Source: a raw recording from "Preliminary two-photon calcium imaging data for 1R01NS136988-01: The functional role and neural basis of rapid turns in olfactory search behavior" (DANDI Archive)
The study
GLNO neurons relay self-motion information through the paired noduli of the fly's central complex to the EPG compass neurons, which track heading. The authors image left and right GLNO neurons in tethered flying flies during mechanical or visual stimulation simulating rotation at different speeds, to ask how mechanosensation contributes to estimating self-rotation during rapid flight turns (saccades).

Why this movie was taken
It is one session of many, with visual yaw motion, from a 3-day-old female Drosophila (sub-16; R76E11-Gal4 driving UAS-GCaMP7f and UAS-tdTomato). Left panel: GCaMP7f, brighter with calcium. Right panel: tdTomato, an activity-independent reference, same field. Channels were identified from their dynamics because the file's labels appear swapped. The two noduli lie one above the other; which is the fly's left is not stated. The clip is a 59.62 s excerpt, 131 frames about 0.46 s apart, each averaging 6 raw frames (about 13 Hz), background-subtracted, smoothed and enlarged 4x. Contrast is fixed but differs between panels; motion and bleaching are uncorrected. Stimulus times, wing movements and scale are not given.

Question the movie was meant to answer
Does calcium in GLNO neurons of the two noduli change during visual yaw motion in flight, and if so, how do the two sides compare?

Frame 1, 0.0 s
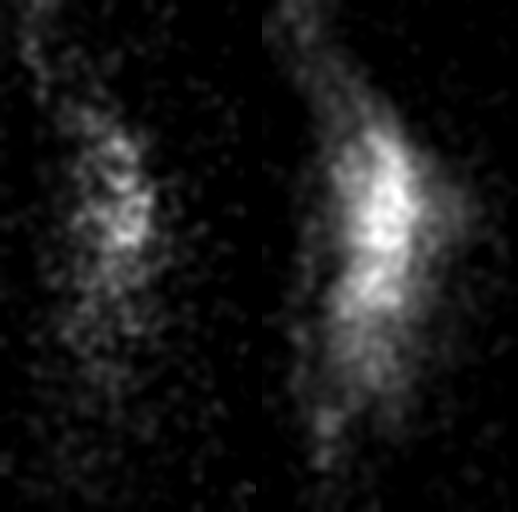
The arbors here belong to GLNO neurons, which gather input in the gall and lateral accessory lobe and send axons into the noduli, a pair of small midline neuropils of the central complex. Connectome work shows that they synapse there onto PEN neurons, which shift the EPG activity bump as the fly turns. A left-right difference in GLNO output could therefore tell the compass which way, and perhaps how fast, the fly is rotating. This session asks whether visual yaw motion alone during flight drives that difference; the mechanosensory comparison lies in other sessions.

GCaMP7f brightens when spiking or synaptic input raises calcium, while tdTomato shows where the membrane-filled arbor lies, whatever its activity. Here tdTomato fills a dense arbor, with a fainter process that is probably the incoming neurite tract at its upper end. Calcium looks low: GCaMP7f is faint and grainy, clearest in patches of the upper arbor and weak in the lower. Because tdTomato is also stronger above, that imbalance may reflect more labelled membrane or better focus rather than greater activity in one nodulus. I treat this as a provisional baseline, since we do not know whether the scene is already moving.

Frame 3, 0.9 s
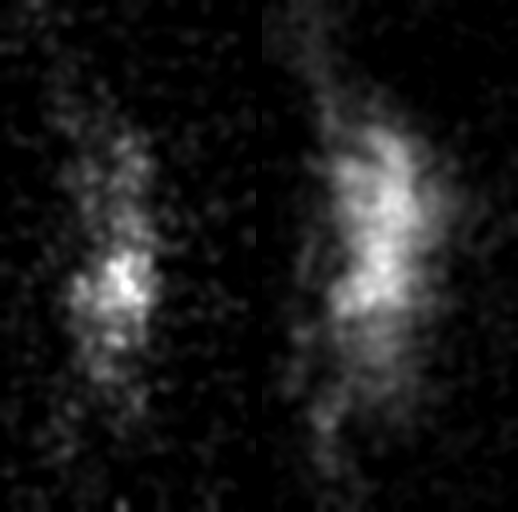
GLNO axons in the lower nodulus have just raised their calcium while those in the upper one have not, so the pair now sends an asymmetric signal. GCaMP7f stays dim half a second in, then jumps within a single frame step in the lower arbor, with a fairly sharp upper edge that probably marks the border between the noduli. The tdTomato there barely changes, so movement or focus is unlikely to explain the jump. The upper arbor's GCaMP7f is slightly weaker than at the start, but its tdTomato has faded too, so this is no evidence of inhibition.

A rise this fast and this local fits a burst of spiking in the GLNO neurons serving one side, letting calcium into their terminals. Rotation-selective visual drive could cause it, but so could a turn command or spontaneous activity, since neither stimulus nor wingbeat is shown. One frame cannot yet tell a brief burst from a sustained response.

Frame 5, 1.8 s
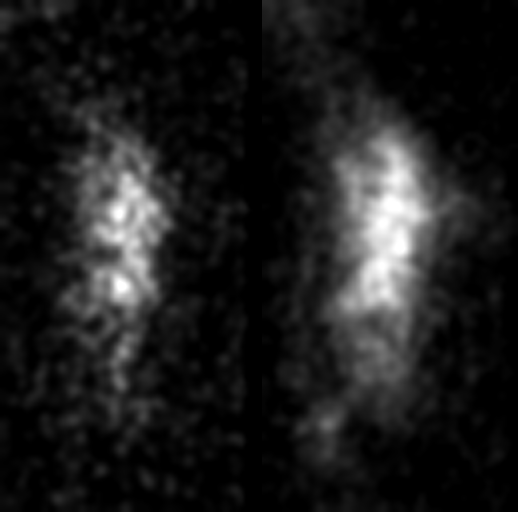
The GLNO pair is in the middle of a handover: calcium in the lower nodulus climbed further to 1.4 s, then fell by about a third as the upper nodulus lit up. GCaMP7f is brightest in the lower arbor at 1.4 s, while the upper arbor is still dim. By 1.8 s signal in the upper arbor has doubled and a bright core remains below, so the two sides are raised about equally. The first event therefore peaked within about a second of its onset, but its decline has only begun.

The lower fall is probably real, because tdTomato dims far less there. TdTomato brightens in the upper arbor by about 15%, too little to explain the doubled GCaMP7f. A drop within one frame step suggests that spiking on the lower side slowed and GCaMP7f began to decay, so this balanced moment need not mean that both sides are spiking together.

A reversal of visual motion or of the fly's intended turn could produce this handover, perhaps sharpened by inhibition between the sides. A single exchange cannot separate these from independent bursts.

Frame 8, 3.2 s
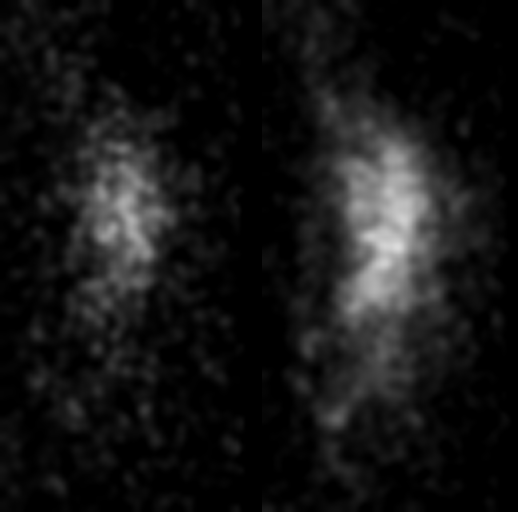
The upper nodulus has taken over the GLNO signal, held its calcium high for about a second and is now starting to fall. The lower arbor loses its last bright core by 2.3 s and is near rest by 2.8 s, while GCaMP7f peaks above in a compact hot spot. That spot dims slightly at 2.8 s, no more than tdTomato does, and is gone at 3.2 s, leaving diffuse signal that is still above rest. TdTomato also dims at 3.2 s, so focus or movement exaggerates that drop, but GCaMP7f loses proportionally more, so calcium is falling there.

Each side has therefore fired one pulse, lower first, and the upper one is decaying more gradually than the lower did. The hot spot may be a cluster of active boutons or a thick axon branch, with calcium concentrated there; its limits are not resolved.

The lower arbor does not rebound as the upper one falls, so release from mutual inhibition alone does not drive it. Separate, direction-linked pulses fit better, though their trigger remains unknown.

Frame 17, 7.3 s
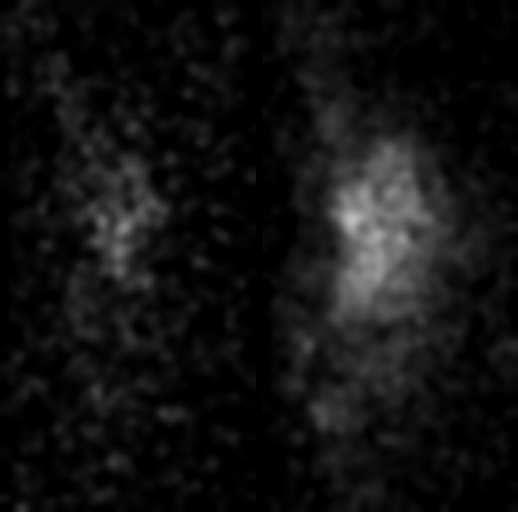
Both groups of GLNO axons stay mostly quiet for the next four seconds, so the pair no longer sends a clear asymmetric signal. The diffuse calcium left in the upper nodulus fades by about 5 s, as expected when spiking has slowed and terminals are clearing calcium. GCaMP7f then remains weak, grainy and about equal on the two sides. At 6.4 s the lower arbor brightens for a single frame to about its dimmest level in the first pulses' aftermath, too weak and brief to call a second pulse.

TdTomato is steady from 4.1 to 5.5 s, then drops by about a quarter on both sides at 6.0 s and stays low, so the brain has probably shifted relative to the focal plane. Weak tonic firing could hide in the noise, especially after that shift.

The earlier pulses therefore look like brief episodes separated by rest. A pause between visual motion bouts would explain the silence, but so would an input that signals only motion onset, or a fly that has stopped turning.

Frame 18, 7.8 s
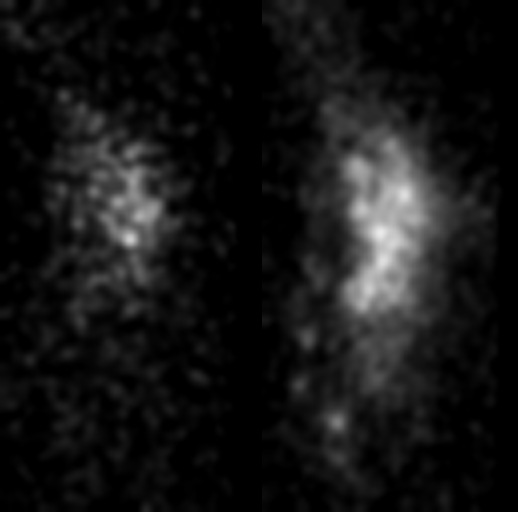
GLNO axons in the upper nodulus gain calcium modestly while the lower ones stay near rest, so the pair may be tipping toward the upper side. GCaMP7f strengthens by about three quarters in the upper nodulus, with a few brighter grains, while the lower one stays faint. TdTomato brightens and sharpens along the whole arbor over the same step, and because it cannot report activity, more labelled membrane has probably come into focus as the brain shifted.

That shift explains only part of the upper gain, because tdTomato rises by about a third on both sides. The lower axons serve as an internal check: their GCaMP7f rises just as much as their tdTomato, as refocusing alone predicts, whereas the upper axons exceed it. A small burst of spiking on the upper side is therefore likely.

This rests on one frame. If spiking has restarted on that side, calcium should keep climbing or hold while tdTomato is steady, as it did in the earlier pulses.

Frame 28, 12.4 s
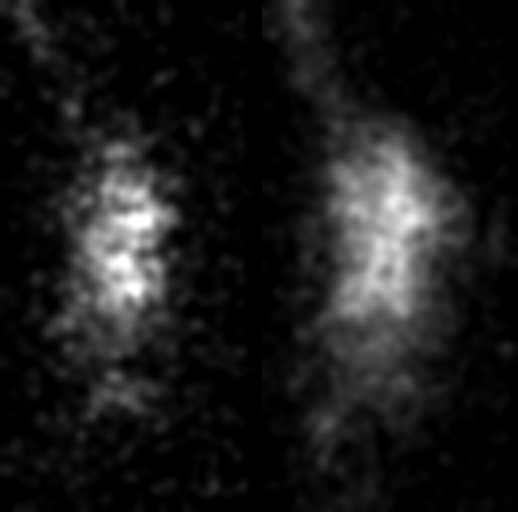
GLNO axons in both noduli now raise calcium together, the first clear shared event. By 12.4 s GCaMP7f is strong in both the upper and lower arbors, with a dimmer narrow gap between them, and a faint patch appears farther down the lower arbor. The rise builds over more than a second from 11 s. TdTomato is close to its 9.2 s level on both sides, so focus cannot explain it.

Before this, the upper gain of 7.8 s held as a plateau until 9.2 s, then ended within one frame step as the lower axons rose weakly. TdTomato did not fall with it, so the upper side sent a real one-sided signal of nearly two seconds, weaker than its first pulse. From 9.6 to 10.5 s the lower side was slightly favoured.

The paired rise shows that the two sides need not alternate. If PEN neurons read the left-right difference, balanced output should shift the compass little. A shared input, such as flight state or arousal, could drive both sides. Opposite pulses in quick succession could also overlap here, because averaging and GCaMP7f decay blur their order.

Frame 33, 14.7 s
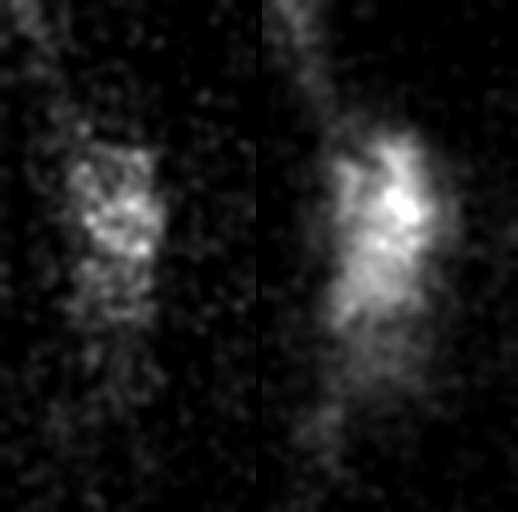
GLNO axons in both noduli hold their shared event for about a second and a half, then leave it out of step. GCaMP7f remains raised on both sides from 12.4 to 13.8 s, falling a little faster below than above. At 14.2 s the upper axons dim while the lower ones stay moderately bright, and at 14.7 s the balance flips: calcium returns to the upper axons and the lower ones fade, with a fairly clear step between the noduli. TdTomato holds or brightens along the arbor through 14.2 s, so the declines are not lost focus. The tail outlasts the lower-side drop seen near 1.8 s, which suggests that spiking tapered instead of stopping at once.

The long overlap favours a common input, such as flight state, over two quick opposite pulses, though it cannot exclude them. The unequal ending suggests that each side still receives its own drive.

The upper gain at 14.7 s occurs with no further rise in tdTomato there, so it may be the start of a one-sided pulse, but it rests on one frame.

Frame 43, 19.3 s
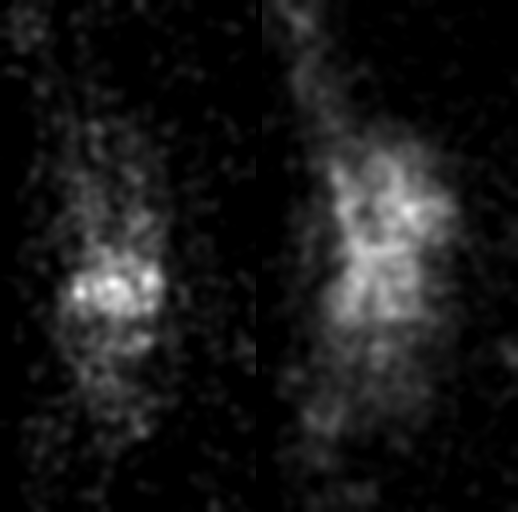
The GLNO pair hands over again, this time from the upper nodulus to the lower, so the asymmetric signal reverses sign in the opposite order to the first exchange. The upper gain at 14.7 s proves to be a short pulse, with a compact bright spot at 15.1 s and weak signal on both sides by 15.6 to 16.1 s. Calcium then rises in the upper axons to a peak at 17.0 to 17.4 s and stays high through 18.8 s, while the lower axons begin to brighten. By 19.3 s the upper side is dim and a bright band fills the lower nodulus, just below the likely border.

TdTomato was already bright at 16.1 s, so focus does not explain the upper rise. It dims and changes texture above at 19.3 s, exaggerating that fall, but stays similar below, so the lower rise is real.

Either side can therefore lead, which argues against a fixed firing sequence. Reversing visual motion or turn commands would fit, with upper-side spiking probably sustained for about two seconds this time.

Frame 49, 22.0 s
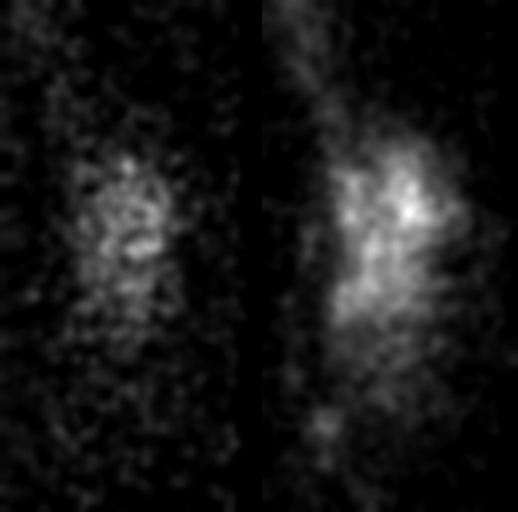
The lower GLNO axons end their pulse within about a second, and the pair settles back to low, roughly balanced output. GCaMP7f in the lower nodulus has lost its brightest core by 19.7 s but still exceeds the upper side; by 20.2 s it is weak and grainy across both. TdTomato stays similar below over those steps, so the fall reflects calcium clearing from the terminals after spiking slowed, not lost focus.

The upper axons regain a little diffuse calcium signal at 20.2 s as the lower ones fall, but it does not build into a pulse. By 22.0 s a few grains are brighter in the upper arbor and near the probable border, no more than the frame-to-frame flicker. The weak signal shared by both sides could be resting fluorescence or low tonic firing.

One side's decline therefore does not necessarily trigger a full pulse on the other, as was also true after the first exchange. This favours input arriving in discrete bouts over a self-sustaining left-right oscillation, although the stimulus remains unseen.

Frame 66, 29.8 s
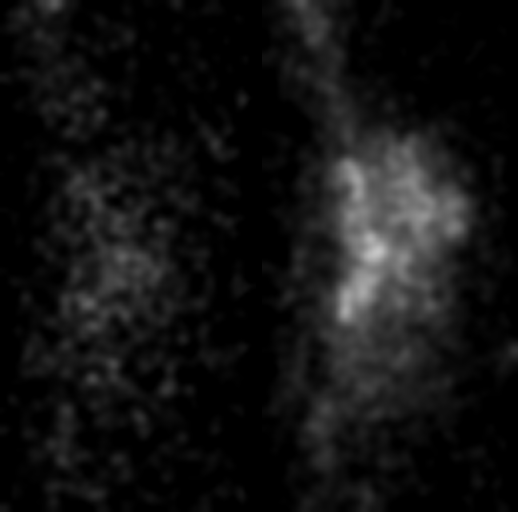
The lower GLNO axons respond twice in this interval while the upper ones stay quiet, so the pair's asymmetric signal repeats with the same sign instead of reversing. GCaMP7f brightens in the lower nodulus from 22.5 s as the upper side drops, peaks at 22.9 s and declines to rest by 24.8 s. It rises again within one frame step at 26.6 s, holds nearly level for about a second and a half, then declines from 28.4 s. By 29.8 s only a faint lower-side excess remains. TdTomato in the lower arbor changes much less than GCaMP7f, so focus does not explain either rise.

The level second response points to maintained drive, since a single brief burst would decay from its peak. Repeated input favouring one side, such as same-direction visual motion or turn attempts, would fit and further weakens the idea of obligatory alternation.

The shared signal at 22.0 s now looks more like low activity than rest, because GCaMP7f is clearly weaker at 25.7 s under comparably bright tdTomato.

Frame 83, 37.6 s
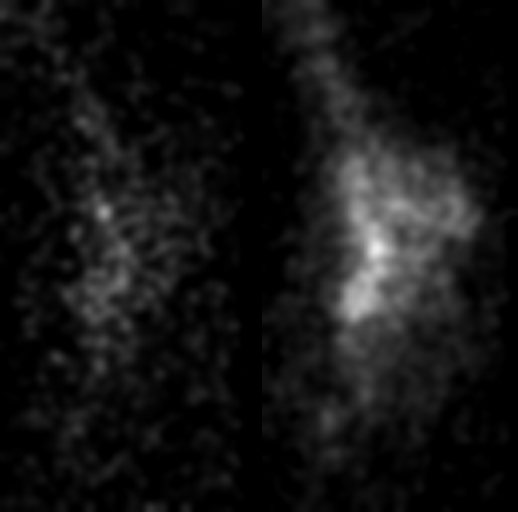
The GLNO pair hands its asymmetric signal from the upper nodulus to the lower again, repeating the order of 17 to 19 s. Calcium is low on both sides to 32.1 s, then rises in the upper axons and stays raised from 32.6 to 34.4 s while the lower stay weak. Within one frame step, at 34.9 s, the upper falls and the lower rises; the lower axons peak at 35.3 to 35.8 s. TdTomato changes far less over these steps, so the exchange is not a focus change. The lower response then drops but leaves a moderate excess through 37.1 s, fading to a slight one at 37.6 s.

The remaining upper signal at 34.9 s could be calcium still clearing, so it does not show both sides spiking together. The lower tail suggests that weaker drive continued for more than a second after the pulse.

The two upper-first handovers lie about 15 to 16 s apart, which hints at a repeated visual sequence, but two examples cannot exclude coincidence or spontaneous turning. The lower-sided run before this did not persist, so the inputs favouring each nodulus remain separately recruitable.

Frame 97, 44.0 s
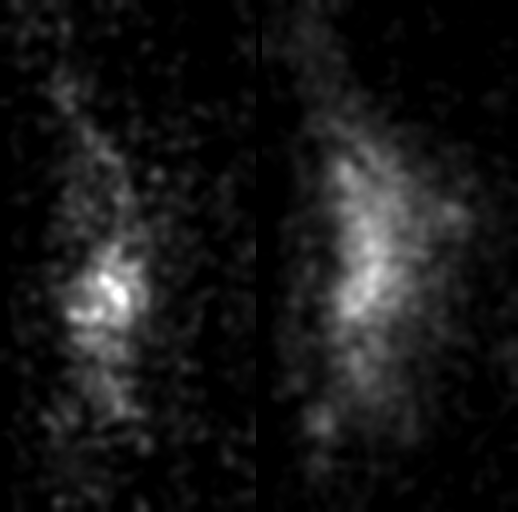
The lower GLNO axons fire twice in this interval, with a longer period of upper-side calcium in between, so the pair's asymmetric signal reverses twice. Both sides are weak until 38.5 s; GCaMP7f then rises in the lower nodulus at 39.0 s and is strong at 39.4 to 39.9 s. From 40.4 s the upper axons rise as the lower core fades, and they stay favoured through 43.1 s. They look diffuse, but relative to tdTomato they are about as bright as near 17 s, so less labelled membrane in focus or bleaching probably makes them look mild. At 43.6 s the lower axons rise sharply and peak at 44.0 s while the upper ones dim. TdTomato below changes little, so the rise is real.

A thin process is visible beside the dim upper arbor at 44.0 s. Its GCaMP7f does not rise with the lower pulse. GLNO neurons innervate the nodulus of their own side [PMC6283239], so it more likely belongs to the upper-side neurons than to an axon supplying the lower nodulus.

This upper-to-lower handover comes about 9 s after the last, weakening the 15 to 16 s repeat suggested earlier. Irregular reversals suit variable motion or turning better.

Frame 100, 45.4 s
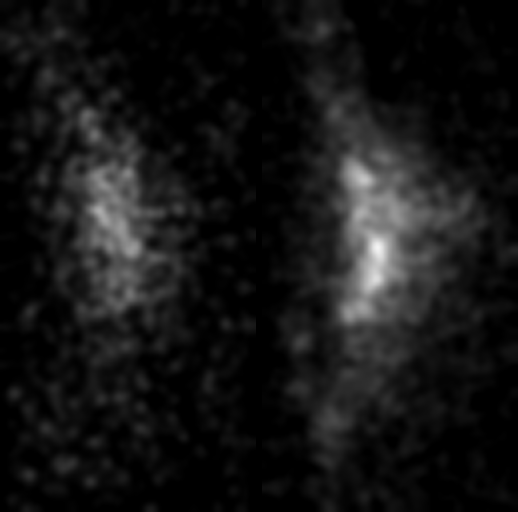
The lower GLNO axons finish their pulse within about a second, and the pair's asymmetric signal then tilts toward the upper nodulus. GCaMP7f loses the lower hot spot by 44.5 s, leaving a patchy glow still clearly brighter than the upper side. By 44.9 s only grainy signal spans both noduli. TdTomato falls much less in the lower arbor, so calcium is truly clearing there.

At 45.4 s calcium rises diffusely in the upper axons, reaching down to the likely border, while tdTomato in the upper arbor changes much less. The thin process beside that arbor brightens with it, as expected if it belongs to the upper-side neurons, though its tdTomato is also somewhat stronger.

The upper rise resembles the activity at 41 to 43 s more than the earlier hot-spot pulses. It follows the lower fall after a weak, balanced moment, so reversed drive or partial release from inhibition could each explain it.

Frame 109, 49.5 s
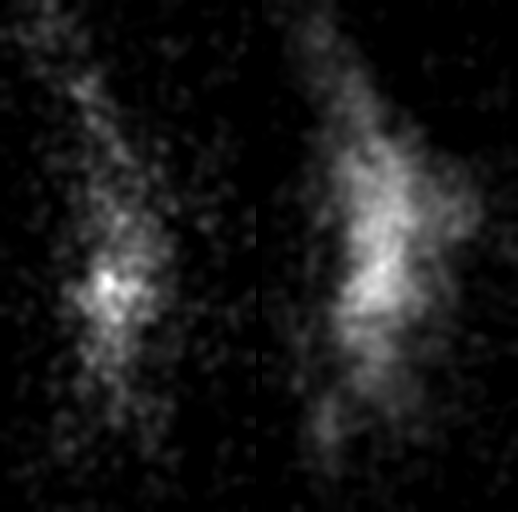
The lower GLNO axons fire two pulses about 2 s apart, with upper-favouring activity before and between them, so the pair's asymmetric signal reverses repeatedly. Diffuse upper calcium persists through 46.8 s, then gives way within one frame step to a compact lower pulse at 47.2 to 47.7 s. By 48.2 s that pulse has largely cleared, at 48.6 s signal returns mainly above, and at 49.5 s the lower hot spot is stronger than before while the upper side is dim. TdTomato stays bright in the upper arbor throughout, so its GCaMP7f falls are not lost focus.

The thin process beside the upper arbor is clear at 49.5 s, but it did not brighten with the lower pulse at 47.7 s, and its tdTomato is now stronger. This gives no support to it being an axon supplying the lower nodulus.

Upper calcium dips each time the lower side fires, as oppositely tuned input or inhibition between the sides would produce. The quicker reversals could follow faster switching of visual direction or turn attempts, but neither is shown.

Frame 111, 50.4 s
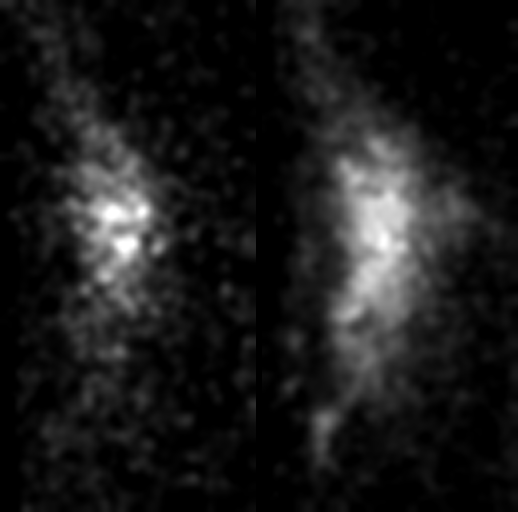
The GLNO pair reverses its asymmetric signal again, this time from the lower nodulus to the upper, with a compact upper response. At 50.0 s GCaMP7f has lost most of the lower hot spot and is moderate on both sides. By 50.4 s several bright spots, probably clusters of active boutons or axon branches, fill the upper arbor just above the likely border, while the lower axons are dim.

TdTomato also brightens in both arbors at 50.0 s, so focus may add to the first upper gain. It barely rises further above by 50.4 s, so the later climb is real calcium entry. Relative to tdTomato the response is about as strong as the upper one near 46 s; it looks brighter partly because more membrane is in focus. The balanced moment may simply be lower calcium clearing as upper spiking begins.

Upper rises also followed the lower pulses at 39.9 and 44.0 s, but the lower responses of 22.9, 26.6 to 28.4 and 35.8 s ended without one. Release from inhibition alone is therefore probably insufficient; fresh drive to the upper side, from reversed visual motion or a turn attempt, fits better.

The thin process stays bright after the lower fall, as an upper-side neurite would.

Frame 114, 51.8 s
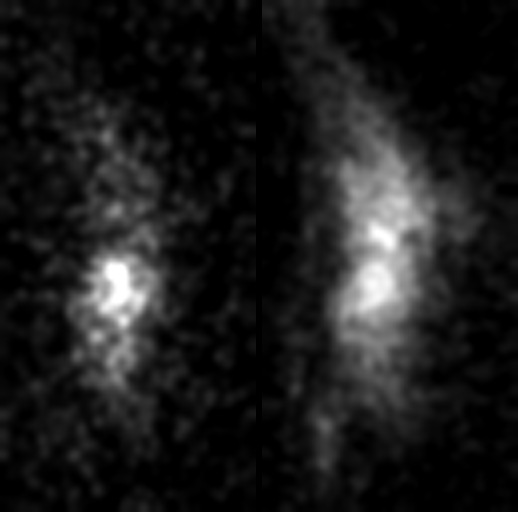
The GLNO pair flips its asymmetric signal back to the lower nodulus. GCaMP7f loses its brightest upper spots by 50.9 s while the lower side is still weak and diffuse. By 51.4 s moderate signal spans both noduli with streaks brightening below, and at 51.8 s a compact lower hot spot stands out against a dim upper arbor. TdTomato also gains a bright patch at the hot spot and dims somewhat above, so movement or signal bleed-through may contribute, but GCaMP7f changes far more.

The upper axons may begin to quieten before the lower ones fire, as weakening drive to the upper side would produce. That early dip is small and lasts one averaged frame, no larger than ordinary flicker, and most of the upper fall coincides with the lower rise. In the handovers at 34.9, 43.6 and 47.2 s, the main upper fall and lower rise also shared one frame step, so inhibition from the lower side remains possible. The mixed moment may again be upper calcium still clearing.

Lower pulses now peak at about 47.2, 49.5 and 51.8 s, roughly 2.3 s apart with upper activity between. Regularly alternating visual motion or turn attempts would fit, but three pulses do not establish a rhythm.

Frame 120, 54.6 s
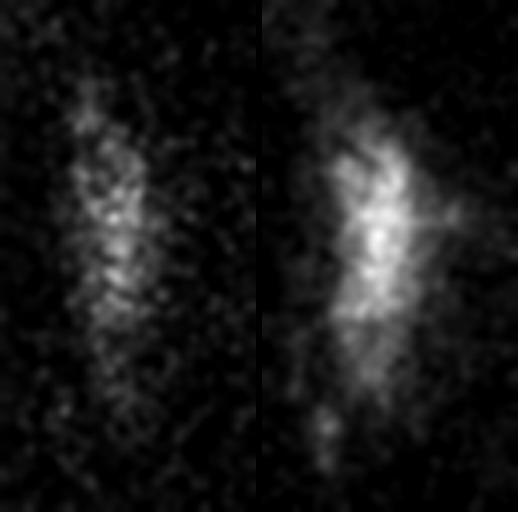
The lower GLNO axons hold a sustained response this time, so the pair's asymmetric signal favours that side for more than two seconds instead of flipping back quickly. GCaMP7f stays near its peak in the lower hot spot from 51.8 to 53.2 s, then falls over about a second and is only moderately raised at 54.1 s. TdTomato stays fairly bright there, so calcium is really falling. Earlier pulses on this side near 44 to 50 s peaked for one or two frames, so spiking was probably maintained here and then stopped or slowed; the fall itself is only slightly slower than after those pulses. Longer rotation in one direction or a longer turn command would fit.

A dimmer region below the hot spot rises and falls with it, so it probably holds axons of the same side driven by the same input.

The upper axons stay dim until the lower signal is well down, then gain at 54.6 s, leaving the sides roughly balanced. TdTomato changes little above, so the gain is probably real. No separate lower pulse appears near 54 s, so the roughly 2 s repeat does not continue.

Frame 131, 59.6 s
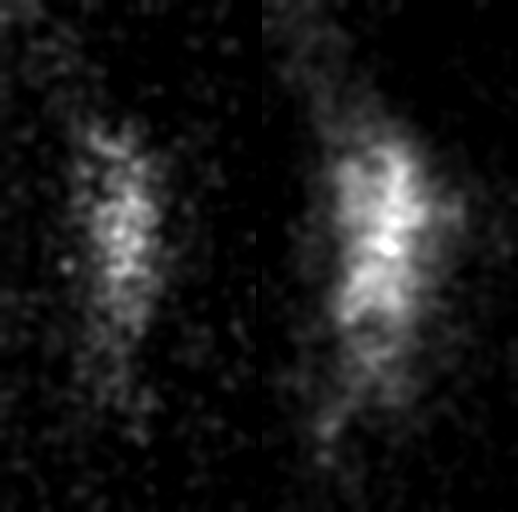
The upper GLNO axons now hold their calcium high for most of three seconds, after one last brief lower pulse, so the pair's asymmetric signal settles on the upper side. The balanced gain at 54.6 s gives way to a lower rise at 55.0 s that lasts one frame; both sides are weak at 55.5 s. GCaMP7f is then strong in the upper nodulus from 56.4 to 59.2 s, concentrated just above the likely border, with a partial dip at 57.3 s, while the lower stays dim and diffuse. TdTomato changes much less over the response, so better focus does not produce it. By 59.6 s the hot spot has faded under little-changed tdTomato, leaving moderate signal across both sides.

Such persistence fits sustained or closely repeated drive, perhaps longer rotation in one direction, more than an onset-only input. Across the clip, calcium changes in both noduli, usually in opposition and once clearly together. That could carry turn direction, but without stimulus or wing timing, visual yaw cannot be separated from turn commands or spontaneous activity.

